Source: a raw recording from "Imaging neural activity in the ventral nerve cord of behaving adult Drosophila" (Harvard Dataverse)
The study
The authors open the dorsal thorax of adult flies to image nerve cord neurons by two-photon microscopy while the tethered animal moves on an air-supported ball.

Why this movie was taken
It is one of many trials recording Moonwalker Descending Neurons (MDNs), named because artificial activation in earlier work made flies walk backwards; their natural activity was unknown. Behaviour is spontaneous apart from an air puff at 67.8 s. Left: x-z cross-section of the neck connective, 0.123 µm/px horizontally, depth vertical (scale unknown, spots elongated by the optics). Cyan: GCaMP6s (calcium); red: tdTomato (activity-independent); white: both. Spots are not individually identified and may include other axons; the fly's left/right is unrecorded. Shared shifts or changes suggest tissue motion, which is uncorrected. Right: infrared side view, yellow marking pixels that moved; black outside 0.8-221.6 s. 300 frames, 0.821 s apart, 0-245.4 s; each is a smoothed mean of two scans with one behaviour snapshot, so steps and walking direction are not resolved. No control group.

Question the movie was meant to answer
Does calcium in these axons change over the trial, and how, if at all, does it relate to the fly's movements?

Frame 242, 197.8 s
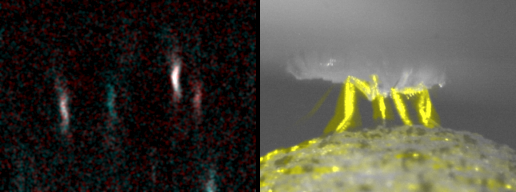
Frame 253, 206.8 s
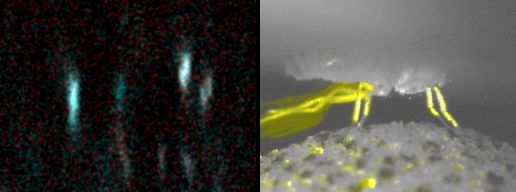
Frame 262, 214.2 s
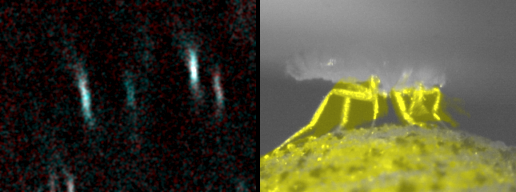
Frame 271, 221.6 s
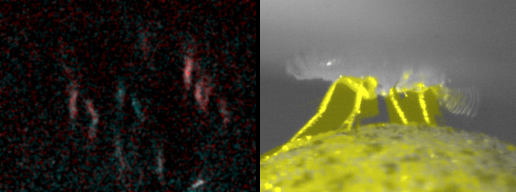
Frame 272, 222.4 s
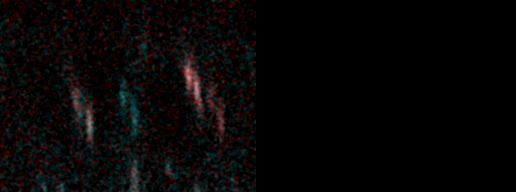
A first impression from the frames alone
Calcium plateau collapses soon after vigorous movement starts. Frames: GCaMP6s is still high at 214.2 s as legs and ball start moving, tdTomato is regaining dominance at 216.7 s, and by 218.3 s it dominates. The same sequence runs from 111.6 to 114.9 s and then to 118 s. The fall is much faster than the slow decline during the preceding stillness, which suggests that spiking stopped rather than slowly faded. Inference: a forward-run command, or feedback from stepping, may inhibit these neurons, a possible mutual exclusion between locomotor programs.

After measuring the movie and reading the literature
Backward-walk neurons often quiet after standing ends
In one fly, calcium in axons labelled as backward-walking command neurons more than halved within five seconds after 7 of 10 movement starts, but it drained no faster than when bursts ended in the middle of walking, and a second fly did not show the pattern, so there is no sign of a special shut-off signal at movement onset.

What came out against the proposed mechanism comes first. If a run command or stepping feedback silenced these neurons, calcium should drain faster at movement onset than when bursts end for other reasons. It does not: seven onset falls and nine falls inside ongoing walking have the same decay constants (p=0.92), and onset-aligned falls do not beat time-shifted behaviour (p=0.29, ten events). Membrane potential and walking direction cannot be tested here.

The event itself is real. As legs and ball began moving at 214 s, the green/red ratio in all three shallow profiles fell to about a third to a half within five seconds, after a slower decline during standing. The spots jump, but tdTomato holds steady, and the fall survives fixed regions and either display scaling. Averaging of two scans blurs timing below about a second; it cannot create a four-second fall in one colour. Of the reader's parallels, those at 10 and 111 s also fall after onset, though calcium there was rising beforehand. At 202.7 s movement began without a fall.

Across this fly's three trials, 7 of 10 high-calcium onsets halve within five seconds, 5 within four. Calcium is higher in stillness in each trial (p=0.006 or less), and 11 of 16 standing bouts carry a plateau; five do not, and one bout declines while still. The second fly shows no state difference (p=0.38), 1 of 3 onsets falling, and bursts that collapse in stillness. The pattern therefore belongs to one of two flies.

The simplest account is that drive to these axons, sustained during most stands of this fly, ends around or some seconds after movement begins (delay to a clear fall 0.8-4.9 s). The ratio then falls near the indicator's own limit: the authors' half-decay of 1.14 s is about 1.65 s as a time constant. That supports the reader's 'spiking stopped', as inference; why it stopped is untested, and a short backward or pushing bout at onset is not excluded.

The source paper links calcium rises to brief backward walking and, in the passages read, does not treat falls or standing. Larval circuit work found MDNs blocking forward movement without direct reciprocal inhibition. Rest-encoding ascending neurons and a few rest-encoding descending neurons are already known. What is left as new is a standing-linked signal in presumed MDN axons of one fly, which needs the original ball tracking and more animals.

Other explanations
1. Active inhibition at run onset (the first reader's idea). For: 7 of 10 fly-1 onsets halve in 5 s. Against: decay no faster than in walking without onset (p=0.92); not beyond shifted behaviour (p=0.29); time to 75% varies 0.8-4.9 s over 8 onsets; two fly-1 onsets (90.3 and 128.8 s) are followed by a rise first. About 10%; indicator kinetics would hide a difference between inhibition and loss of drive.

2. Bursts end on their own clock and standing merely coincides. For: 9 fly-1 falls occur in walking with no recent onset, and fly-3 bursts end in stillness (3 of 9 measured falls). Against: plateaus of over 20 s in long fly-1 stands and the significant state difference. About 15%.

3. Motion or defocus. For: spots split and jump at onset. Against: tdTomato steady, ratio falls progressively with masks or fixed regions. About 2%.

4. The first movement is a short backward or pushing bout driven by the plateau, with calcium falling as forward walking follows. Direction is unresolved, so this is untested and could overlap with the best explanation. About 15%.

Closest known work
Nearest: PMC6197219 (opened, passages): same axons, indicator and dataset; reports rises before backward walking. Left as new: in one fly, calcium high in most stands and usually falling after movement starts.
PMC10076225 (opened, passages): rest-encoding ascending neurons by two-photon imaging; same state link, different cells.
PMC9605690 (opened, passages): a very small fraction of descending neurons encode resting; no MDN named among them in the passages read.
PMC7710706 (opened, passages): MDN outputs switch resting or forward walking to backward; no MDN recording at forward onset found.
PMC6097840 (opened, passages): larval MDN blocks forward movement via Pair1; direct monosynaptic reciprocal inhibition not observed, so it lends no support to the reader's reverse inhibition.
PMC8298091 (opened, passages): MDN-Pair1 persists in adults; Pair1 activation arrests forward walking.
PMC11446846 (opened, passages): walk-halt coactivation including MDN; no natural MDN activity found.
PMC11186778 (opened, passages): MDN stimulation recruits other descending neurons weakly.
PMC13001486 (opened; search terms gave no relevant passage).
PMC10168698 (search result only): serotonergic neurons inhibited during walk; different cells.

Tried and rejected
Motion/defocus and display or mask artefact: rejected. Faint cyan-only central profile as within-frame reference: too dim and mobile to use. Faster decay at onset than elsewhere: not found (p=0.92). Onset-aligned fall beyond circular shifts: not found (p=0.29; weak test, since shifted onsets yield few high-state events). Halving count under other thresholds and windows: 4-6 of 8 up to 5-8 of 11, so stable to threshold but not to window. Pattern in the second fly: not found. Walking direction and sub-second order: not measurable at one snapshot per 0.82 s. Searches for MDN recordings at run onset: none found.

